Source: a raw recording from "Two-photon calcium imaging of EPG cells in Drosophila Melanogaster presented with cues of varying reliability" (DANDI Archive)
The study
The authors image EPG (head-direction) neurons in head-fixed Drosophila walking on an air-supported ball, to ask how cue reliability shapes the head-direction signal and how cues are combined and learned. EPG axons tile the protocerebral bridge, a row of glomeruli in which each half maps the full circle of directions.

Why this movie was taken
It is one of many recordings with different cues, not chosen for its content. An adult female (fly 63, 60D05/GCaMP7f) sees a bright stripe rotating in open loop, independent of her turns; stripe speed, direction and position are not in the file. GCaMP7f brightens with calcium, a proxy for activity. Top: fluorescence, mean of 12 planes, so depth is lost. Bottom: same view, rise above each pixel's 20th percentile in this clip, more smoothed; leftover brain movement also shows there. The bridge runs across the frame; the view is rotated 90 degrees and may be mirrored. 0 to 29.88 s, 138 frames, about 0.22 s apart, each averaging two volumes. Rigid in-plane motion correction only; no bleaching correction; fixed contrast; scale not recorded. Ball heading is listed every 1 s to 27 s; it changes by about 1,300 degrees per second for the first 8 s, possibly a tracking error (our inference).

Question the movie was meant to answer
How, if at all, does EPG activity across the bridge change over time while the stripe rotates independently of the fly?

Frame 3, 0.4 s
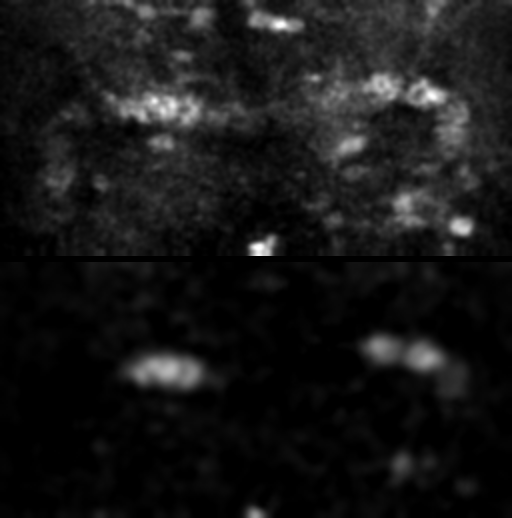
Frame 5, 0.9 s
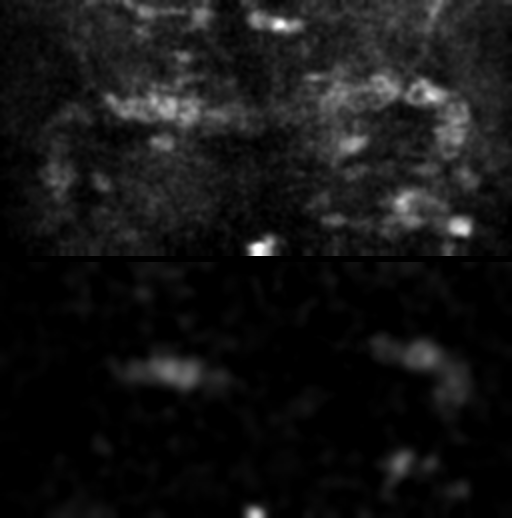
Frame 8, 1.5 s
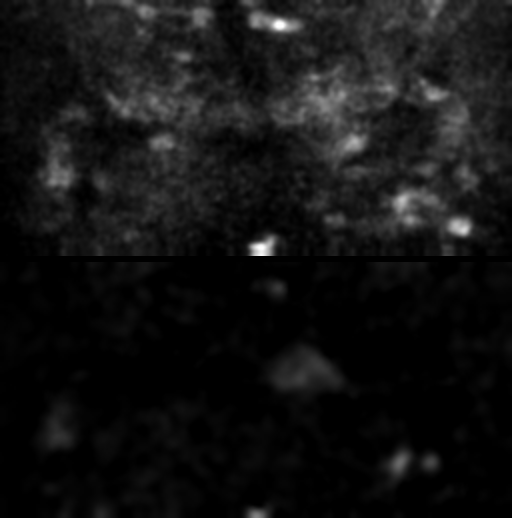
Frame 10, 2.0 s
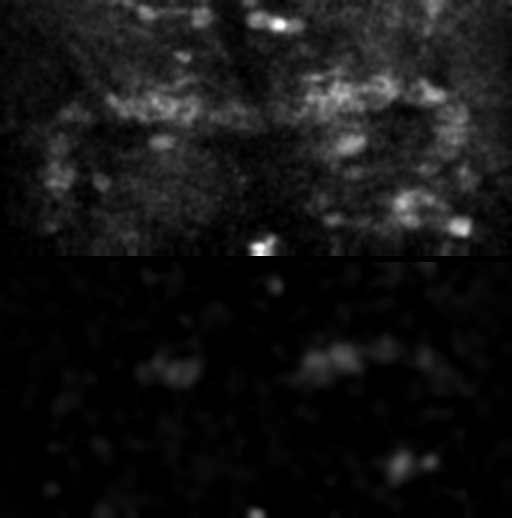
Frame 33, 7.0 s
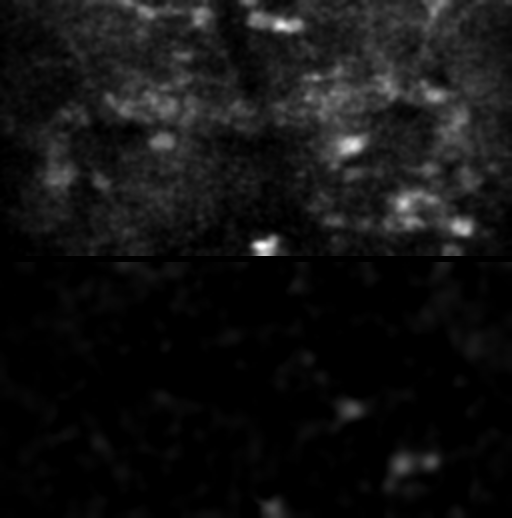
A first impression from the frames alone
Glomeruli at the map's ends are recruited gradually, later than the main gain step. The central part of the bump strengthens within about one cycle at 9 s, but the map ends fill in over later cycles. The far limb tip is weak at 9.4 s, brighter at 10.9 s and intense by 17.0-18.8 and 26.4 s. In the original pair, the outer limb and the matching midline end of the other half are minor at 2.4-4.1 s, partial at 10.0 s and strong at 17.9-27.3 s. Both copies of the crossing headings appear to gain together, so the early silent crossings may reflect headings that were not yet well driven. Inference: heading-specific facilitation or plastic change of visual ring-neuron input during repeated stripe laps. A slow tilt or depth shift could also brighten limbs and midline.

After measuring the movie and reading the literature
Late-brightening ends of the fly's compass map
When a fly's compass signal suddenly strengthened in one recording, the ends of the map kept brightening for a few more laps of the visual cue, but this movie cannot tell learning from a moving activity pattern or a slow shift of the imaged brain.

The tests that would decide the cause could not be run: planes are averaged, stripe position is missing, and the ball trace is unreliable before 8 s. What follows is a confirmed sight with an unresolved cause.

A stripe circling the fly drives a bump of compass activity along the bridge, which carries two copies of the heading map. At about 9 s the bump strengthens everywhere, and central regions reach final size within a lap. The ends keep growing: of 12 stretches of bridge, the two tips and two midline stretches are the four that grow most after the first strong lap. The left tip needs until about 18.6 s, its midline partner only until 13 s. The reader's wording is too broad, since the middle of the left limb and most of the right limb step up early.

Does this mean heading-specific learning? It is seen in one movie, partly in 1 of 3 other testable movies, and that one is from the same fly, where the left tip instead steps at once. The one other fly does not show it. The two copies of an end heading both start low, as learning would predict, but do not follow one time course. The divergence between copies is suggestive only; its slopes are about one to two and a half standard errors.

Could averaging or brain movement have produced it? In part, yes. Averaging 12 planes would turn a depth or tilt shift into brightening, and correction was only in-plane. Resting light rises where late growth is largest (rho 0.755 over 12 stretches), and the main change off the bridge begins at the same time. Yet 17 of 26 off-bridge spots are steady, the link almost vanishes when time is removed, a non-end region also raises its resting light, and another fly's recording has changing spots without late ends. Drift is therefore plausible, not shown. Movement of the bump itself is supported: its centre shifts together in the two half-maps, r = 0.81-0.95 in 2 of 2 movies of this fly. Offset, broader coverage and plasticity would all do that.

Gain is higher during turning in 3 of 3 comparable movies. That agrees with published work in which bump amplitude follows rotational speed, partly through dopamine (PMC9729112). What remains new is a delay at the map's ends in one fly. The source passages read do not report it; figures were unavailable. I rate it a largely ordinary gain change with an unexplained remainder.

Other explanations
(a) Bump coverage alone: stripe-to-bump offset or bump breadth changes with gain, without plasticity (about 25%). For: covarying bump centres; L15-21 and R80-85 overshoot in the first strong lap and then fall as the ends fill; end activity comes and goes in 15982066. Against: does not explain resting-light rise at the left tip. Stripe position is absent, so offset is untested.

(b) Heading-specific plasticity of ring-neuron input (about 12%). For: R64-68 and its left-tip partner both start low; L48-54 and the last right-limb points are both late. Against: copies do not share one time course (R64-68 full by 13 s, left tip 18.6 s; L48-54 late, R109-114 early); the left-tip heading steps at once in 15982047; absent in the one other fly. The copy-divergence evidence is itself weak: tip/partner ratio slopes are 1.09±0.66 and 0.45±0.40 %/s here, 1.32±0.49 and 0.40±0.93 in 15982047, against -0.17±0.29 and 0.46±0.48 for a central pair.

(c) Depth or tilt drift alone (about 8%). Central gain step and covarying bump centres speak against it; planes not available.

(d) Bleaching, saturation or display scaling: unlikely; signals rise, saturation is small and raw units were used. The remaining 5% is unassigned.

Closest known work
Nearest: PMC9729112 (opened, passages). Bump amplitude rises with rotational speed, partly through ExR2 dopamine, and ExR2 activation with a rotating bar transiently raises amplitude per cycle. Same: open-loop bar, whole-bump gain per lap. Left as new: only the one-to-four-lap delay at the ends of the bridge map, in one fly, cause unknown.

PMC5440168 (opened, passages): EPG bump amplitude varies with angular velocity; no end recruitment in passages read.

PMC12321575 (opened, passages): source; plastic ring-neuron input raises bump amplitude in the model; no end recruitment found.

PMC12724720 (opened, passages): plasticity and speed-linked EPG activity; different measurement.

PMC7318612 (abstract only): axial motion artefact in two-photon imaging, mice.

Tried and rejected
Whole outer limbs late: rejected, L8-14 and R109-114 step nearly with the centre. Depth drift as the proven cause, my first reading: withdrawn after time-removed correlations and counts of off-bridge spots. Drift-free control in 15982066: withdrawn, 9 of 21 spots change there. Simple gain ramp across one sweep: does not explain late L48-54 in both movies of fly 63. Main-movie end amplitudes correlate with the off-bridge component (left tip 0.72) but equally with time (0.71). No paper on bridge-end recruitment found in the one search aimed at it; two known ring-neuron plasticity papers were not returned.

